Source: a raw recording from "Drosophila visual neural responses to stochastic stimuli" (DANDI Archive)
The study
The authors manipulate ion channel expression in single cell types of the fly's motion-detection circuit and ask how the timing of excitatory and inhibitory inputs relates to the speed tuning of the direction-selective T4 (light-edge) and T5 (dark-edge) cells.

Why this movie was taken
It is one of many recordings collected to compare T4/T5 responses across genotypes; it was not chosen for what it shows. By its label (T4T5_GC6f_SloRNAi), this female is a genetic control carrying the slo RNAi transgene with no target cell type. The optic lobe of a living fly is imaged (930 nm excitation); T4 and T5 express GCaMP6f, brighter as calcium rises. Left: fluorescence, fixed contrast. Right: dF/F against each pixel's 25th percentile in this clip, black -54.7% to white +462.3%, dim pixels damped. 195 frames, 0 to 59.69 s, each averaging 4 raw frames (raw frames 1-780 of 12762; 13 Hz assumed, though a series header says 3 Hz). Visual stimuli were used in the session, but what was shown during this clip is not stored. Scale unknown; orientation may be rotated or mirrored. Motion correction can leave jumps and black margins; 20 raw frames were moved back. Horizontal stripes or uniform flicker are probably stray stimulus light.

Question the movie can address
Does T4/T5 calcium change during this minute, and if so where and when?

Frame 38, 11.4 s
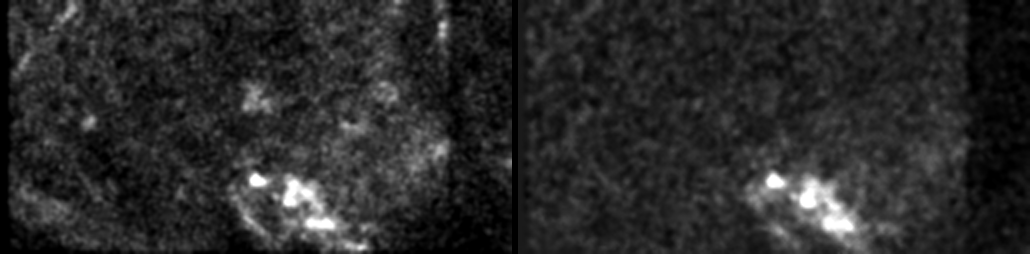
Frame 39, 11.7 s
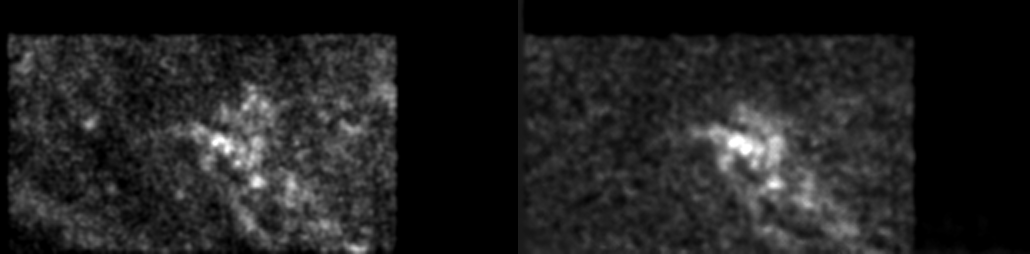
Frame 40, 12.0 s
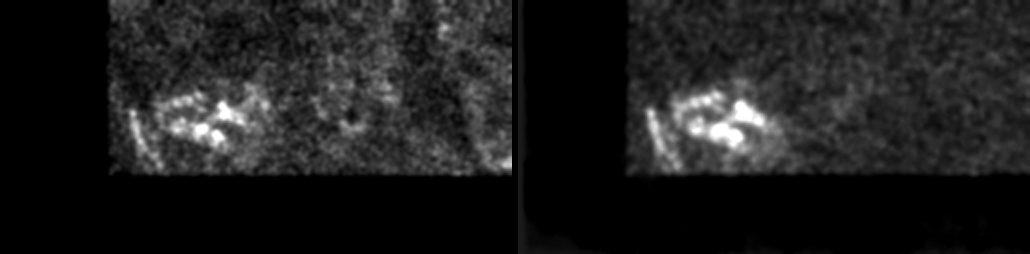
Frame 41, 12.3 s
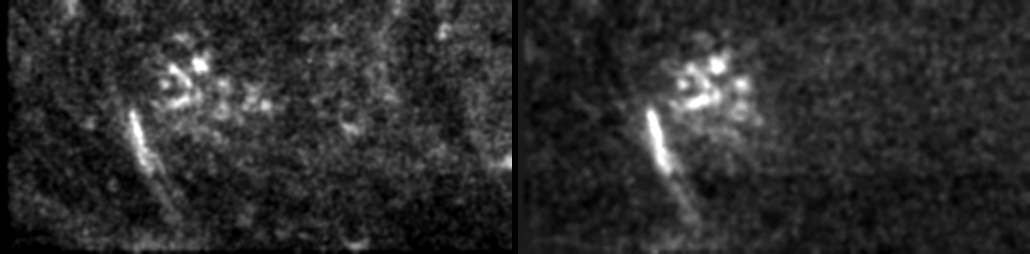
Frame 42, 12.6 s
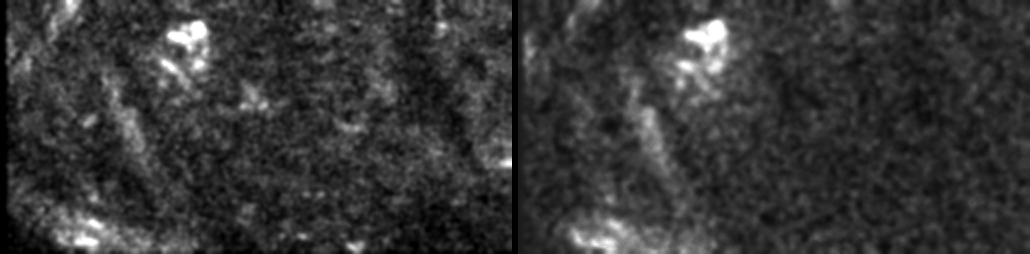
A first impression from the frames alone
Sites may sort by glow polarity whatever the sweep direction, which could reveal which neuropil is which. Seen: the lower-corner neuropil and the short lower-border bar are strong in the rising-glow bursts (about 10.2, 11.1, 35.7, 37.2, 57.8, 59.1 s) and weak or absent in the falling-glow bursts. The bent process on the far side is strong at 23.7 and 46.8 s, both falling glow with opposite sweeps, and is not visibly raised in the sampled rising-glow frames. The central cluster and neighbouring neurites respond in all complete bursts. Established: T4 dendrites are in the medulla, T5 dendrites in the lobula, and both send axons to the lobula plate. Inference: a light-only zone, a mixed zone and a dark-only zone, lying in that order across the field, could be medulla, lobula plate and lobula. That would give an anatomical assignment the notes left open. The glow is only a proxy for edge polarity.

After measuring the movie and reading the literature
Light-edge zone fits medulla; far-side lobula unproven
In this fly and three other control flies a curved strip of brain tissue responds far more when the scene brightens than when it darkens, in both sweeps, as expected for medulla dendrites of the light-edge T4 cells, but the idea that a spot on the far side marks the lobula is not established.

The tests that would settle this, an anatomical stack, single-type drivers and a stimulus log, are unavailable. Every neuropil name below is therefore inferred.

T4 cells signal moving light edges from dendrites in the innermost medulla, T5 cells dark edges from the lobula; both send axons to the lobula plate, whose layers sort by direction. A medulla strip should answer light edges whatever their direction. The lobula plate should answer both polarities but be picky about direction.

The clip holds two full rising-glow bursts, two full falling-glow bursts and one truncated rising one. The order of lit sites reverses between successive pairs, giving an inferred two-by-two design.

The corner behaves like medulla: 321, 477 and 199 in three of three rising bursts, against 55 and 2 in the falling ones. The 55 exceeds quiet windows (at most 28), so 'light-only' is slightly too strong. In three informative control flies, 7 of 9 boxes in the matching band had light peaks at least twice the dark ones in both sweeps; one box was silent and one fell just short. One of these flies has dark peaks up to 228. A fourth fly agrees but prefers light everywhere, so it proves little; a fifth lacks the band.

The middle behaves like lobula plate: both polarities occur, in two adjacent bands preferring opposite sweeps. The central cluster follows direction, not polarity, against the first reader's note. The bar is light-biased but rises by 112 in one falling burst.

The bent process does prefer falling glow, 361 and 427 against 41, 71 and 47. Surrounding tissue mostly responds in one dark sweep (204 against 85-90), which fits T5 terminals in a directional layer. Two other flies also have far-side dark-preferring patches, which I had missed. They respond mainly in one sweep, so lobula is not excluded but remains less likely (12%). Dark-preferring fibres at upper left in three other flies hint that the lobula lies off-frame there; in this movie that pattern fails in one sweep (74 against 112).

Polarity preference agrees across sweeps beyond chance overlap (rho 0.57; 1 of 254 shifts as high). Averaging and registration cannot easily produce it: blanked margins remove signal, and stray light changes by tens of units, not hundreds.

The nearest paper opened already images T4 dendrites in the medulla and T5 dendrites in the lobula from a shared driver, finding ON and OFF preference. Another sorts terminals by contrast and direction. The source paper could not be opened. What remains is a way to place this imaging plane, not a discovery.

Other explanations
1. Medulla - lobula plate - lobula across the field (first reader). For: light-preferring corner, mixed middle, bent process dark in both sweeps; far-side dark-preferring patches in two other flies (15982825: D1 71, D2 193 against 48, 90; 15982330 far right: D1 237, U1 34, but D2 42 at quiet level 41). Against: those patches follow mostly one sweep, unlike dendrites of all four subtypes; the bent process is small, and tissue around it is mainly D2 (204 against 85-90 in the other three); the bar lies near it, not near the corner. About 12%.
2. General light bias rather than medulla. For: middle median index 0.12 to 0.30 in the controls, 0.58 in 15982424. Against: corner median index here 0.69 and 0.83. About 5%.
3. Stray stimulus light. Against: hundreds of units, local and phasic, while tissue-free patches change by tens and stay raised. Under 3%.
4. Sparse sampling of cells. Likely for bent process and bar (about 75%); under 10% for the corner.
5. Registration, averaging or excerpting. Four-frame averaging cannot create polarity; blanked margins (frames 39-40) hide part of U1 at corner and upper left and would lower, not raise, it. The display's dF/F was not used for the numbers. The one-minute excerpt limits repeats. Under 5%.

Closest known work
Nearest, opened (passages): PMC10673857 imaged T4 dendrites in the medulla and T5 dendrites in the lobula from a shared driver; T4 regions preferred ON, T5 regions OFF edges. Same principle. Differs: red indicator, expanding discs, small chosen fields; here location is inferred from polarity. Left as new: nothing in principle, only its use to place this plane.
Also opened, passages: PMC7069908, review of T4 ON, T5 OFF and four direction layers. PMC13211874, sorts lobula plate axon terminals by contrast and direction. PMC5582866, anatomy and pixelwise direction selectivity. PMC6797552, EM: T4 neurites in medulla bundles, lobula to lobula plate axons in separate sheets; no activity. PMC5047565, direction maps, no light/dark split found in the passages read.
Not openable: PMC9474608, PMC4664581.

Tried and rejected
- Glow as cause of the corner signal: rejected on size, shape and timing.
- Cluster responding in every burst: rejected.
- Corner 'light-only' in all flies: withdrawn; 15982330 has dark peaks of 66-228 and 20-61, and a quiet window there reaches 108.
- 15982424 as an independent repeat: set aside, light-dominated plane.
- My earlier statement that no other fly has a far-side dark-preferring patch: withdrawn.
- Concordance within the corner: rho -0.05, because it is uniformly light-preferring.
- Literature on tract polarity: searches ran out.

